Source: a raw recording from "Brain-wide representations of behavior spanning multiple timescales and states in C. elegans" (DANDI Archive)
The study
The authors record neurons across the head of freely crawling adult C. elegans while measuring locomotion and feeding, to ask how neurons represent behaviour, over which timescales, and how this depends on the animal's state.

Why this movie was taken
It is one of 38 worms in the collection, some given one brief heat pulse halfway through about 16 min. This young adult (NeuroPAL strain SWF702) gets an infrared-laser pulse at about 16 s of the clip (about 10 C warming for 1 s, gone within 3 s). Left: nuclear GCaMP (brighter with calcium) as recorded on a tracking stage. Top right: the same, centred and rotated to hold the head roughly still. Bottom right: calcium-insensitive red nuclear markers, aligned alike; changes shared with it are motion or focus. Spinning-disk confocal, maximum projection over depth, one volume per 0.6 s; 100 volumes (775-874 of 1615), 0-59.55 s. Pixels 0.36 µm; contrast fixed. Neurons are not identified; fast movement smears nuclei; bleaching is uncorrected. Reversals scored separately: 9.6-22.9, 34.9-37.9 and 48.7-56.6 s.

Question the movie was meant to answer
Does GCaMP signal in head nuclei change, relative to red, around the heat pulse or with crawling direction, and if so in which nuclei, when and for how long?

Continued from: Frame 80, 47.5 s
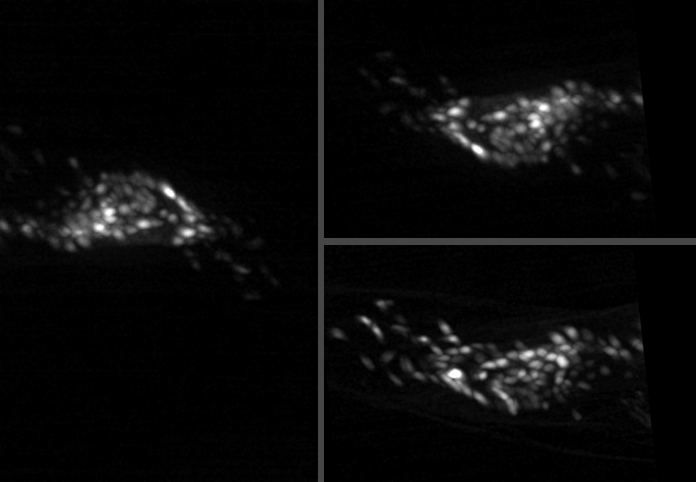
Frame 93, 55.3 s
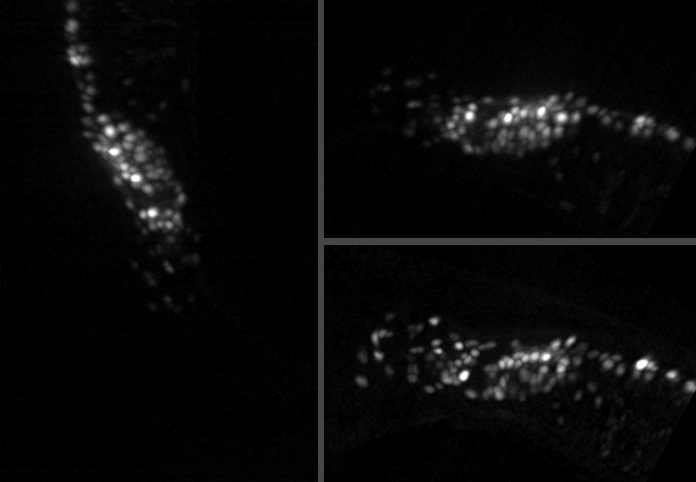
The worm backs up for a third time, and its head circuit re-enters much the same state as in the first reversal. The nucleus at the rear of the anterior group, already high in the last second of forward crawling, stays near its maximum from 49.9 s to 55.3 s without matching red. The dorsal-edge nucleus beside the gap begins to fall at 48.7 s, has halved by 50.5 s and is near its minimum by 55.3 s; the dorsal-rear nucleus declines with it. The nucleus behind the presumed nerve ring climbs from about 50.5 s, and one farther back joins it, completing the same trio. This exchange, more than 30 s after the pulse, means backing can recruit the pattern without concurrent heat. The unidentified cells would suit opposed reversal and forward circuits, though the anterior one leads the switch and the others follow it.

The anterior nucleus stays bright even in the dorsal arch at 55.3 s, so ventral bending is not required. The rearward partner of the nucleus behind the ring, bright after the pulse, stays dim here. Between 52.9 and 55.3 s the head rotates sharply, probably drawn around a curve by the backing body.

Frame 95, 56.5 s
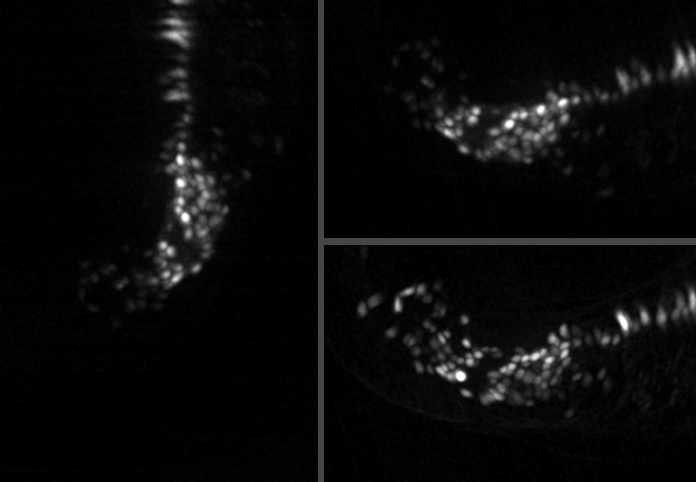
The worm ends its third reversal by turning ventrally, as it did after the other two. Flexion starts at the nose, already tipped toward the presumed ventral-cord side at 55.9 s, and by 56.5 s, essentially the scored end, nose and head curl around that side in a deep bend. Ventral head muscles have probably shortened strongly before backing stops. The cord nuclei smear crosswise in both channels while the head nuclei stay sharp, so the region behind is sweeping sideways fast.

At the rear of the anterior group, the backing-linked nucleus loses its GCaMP dominance by 55.9 s and, at 56.5 s, is only about as bright as its neighbour. Its calcium may be falling with the reversal's end, but so quick a drop could also reflect less overlap or a changed depth. The nucleus behind the presumed nerve ring and the rear pair persist, again outlasting this change. The dorsal-edge nucleus beside the gap shows no clear recovery yet.

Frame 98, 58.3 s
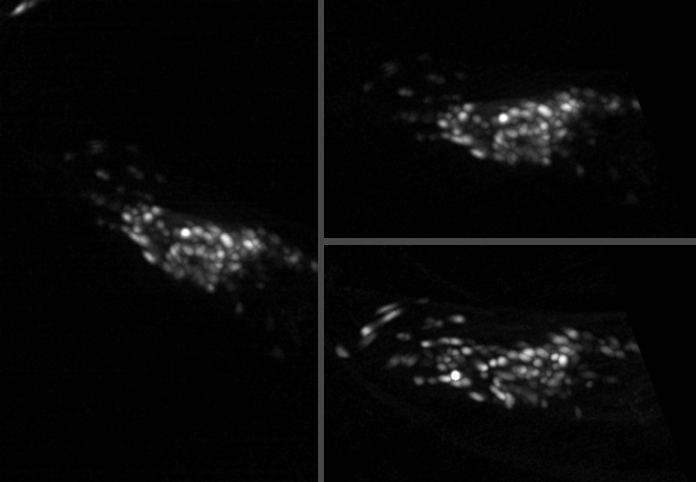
The worm carries its third ventral turn through into a large reorientation. Between 56.5 and 58.3 s the head-neck axis rotates by roughly 95 degrees toward the presumed ventral-cord side. The nose is still ventrally flexed at 57.7 s, while the neck has largely straightened behind it, so the bend has probably passed back into the body as forward crawling begins. By 58.3 s bright, streaked nuclei come into view ahead of the nose. They could belong to the worm's own posterior body, which would mean a tight, omega-like turn, but the rest of the body is out of view.

The nucleus at the rear of the anterior group does not regain its GCaMP dominance as the head opens, which favours a real calcium fall over the overlap I allowed at 56.5 s. The nucleus behind the presumed nerve ring stays the brightest. The rear pair persists, softened by smear, and the dorsal-edge nucleus shows no clear recovery, consistent with a slow return from backing.

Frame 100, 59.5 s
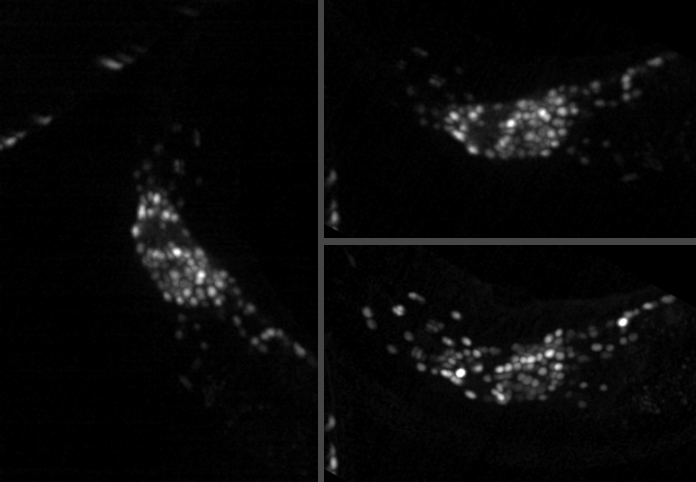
The worm has not finished its third turn: it bends ventrally again although the reversal is over and recorded velocity is now forward. Between 58.3 and 58.9 s head and neck curve around the presumed ventral-cord side, and by 59.5 s the head has rotated about 40 degrees further that way, probably through renewed ventral muscle shortening. A file of labelled nuclei now lies across its path, streaked at 58.9 s and sharper at 59.5 s. These are probably its own ventral-cord motor neurons, supporting an omega-like turn, though the connection is out of view.

The nucleus behind the presumed nerve ring and one at the rear of the main ganglia remain prominent in GCaMP. The rear-anterior nucleus stays undistinguished, and the dorsal-edge one has risen only partly, along with its red. Across the clip, the clearest calcium changes are the exchanges between these last two, in all three reversals and weakest in the short one. The nucleus behind the ring also rises in each reversal and ebbs slowly in forward crawling. Heat brings no general flare; the whole head dims briefly, and one nucleus behind the ring brightens at the pulse.

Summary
The worm's head ganglia combine sensory input with motor state, while ventral and dorsal neck muscles probably contract alternately to bend the head. From 0 to 9.6 s the worm crawled forward with a rhythm of about 4 s. It reversed at 9.6-22.9, 34.9-37.9 and 48.7-56.6 s, and each reversal led into a probably ventral turn, the last perhaps omega-like. During the long first reversal head swings stayed deep, with the neck now leading the nose.

Two nuclei moved oppositely in all three reversals. One at the rear of the anterior group rose and one at the dorsal edge of the presumed nerve-ring gap fell; the exchange was weaker in the short second reversal. A third nucleus, just behind the ring, rose in each reversal and ebbed over several seconds of forward crawling. The heat pulse fell inside the first reversal.

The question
Partly. With direction, yes, without matching red. The rear-anterior nucleus rose from about 7 s, was high at 11.4-16.2 s, halved at 17.4 s, recovered by 21.7 s and was low by 25.3 s. It rose again from 35.5 s, stayed high to 40.3 s, dipped, climbed from about 44 s and stayed high until 55.3 s. The dorsal-edge nucleus halved within about 3 s of the first onset and 2 s of the third, fell by a third in the second, and recovered by 28-32 s and 43.3 s.

With heat, tentatively. GCaMP across the head fell by more than a third relative to red at 16.8 s and recovered over about 3 s. Two other heated worms dipped and three unheated ones did not, so this is probably warming of the indicator rather than silencing. The rear-anterior nucleus fell more than that. The rearward partner of the nucleus behind the ring stepped up by half from 16.2 to 17.4 s, stayed high to about 25 s, was dim by 28.3 s and did not rise in later reversals, making it the best heat candidate. A rear nucleus, already rising before the pulse, climbed strongly by 19.2 s. Nuclei were followed in projection, with overlap, smear and a clipped brightness ceiling.

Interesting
1. The partner nucleus brightened exactly at the pulse, against the general dimming. It may carry a heat-evoked signal lasting about 8-10 s. Confidence is low to moderate, with one pulse during backing. Test: identify it with NeuroPAL and compare pulses given in forward crawling and in backing with unheated reversals.

2. The rear-anterior nucleus rose 2-4 s before the first and third reversals but not before the brief second. It may build toward long reversals rather than merely report backing. Confidence is low with three events. Test: relate its pre-reversal level to reversal duration over many reversals, and stimulate or silence it in forward crawling.

3. All three reversals ended with a probably ventral bend, begun before the scored end at least twice. Turning may be prepared while backing continues; in other worms SAAV activity during reversals predicts ventral turns (PMC11326294). Confidence is moderate, since the ventral side is inferred from the cord and swings also occur within backing. Test: record identified SAAV, SMDV and RIV with whole-body posture, and inhibit them late in reversals.

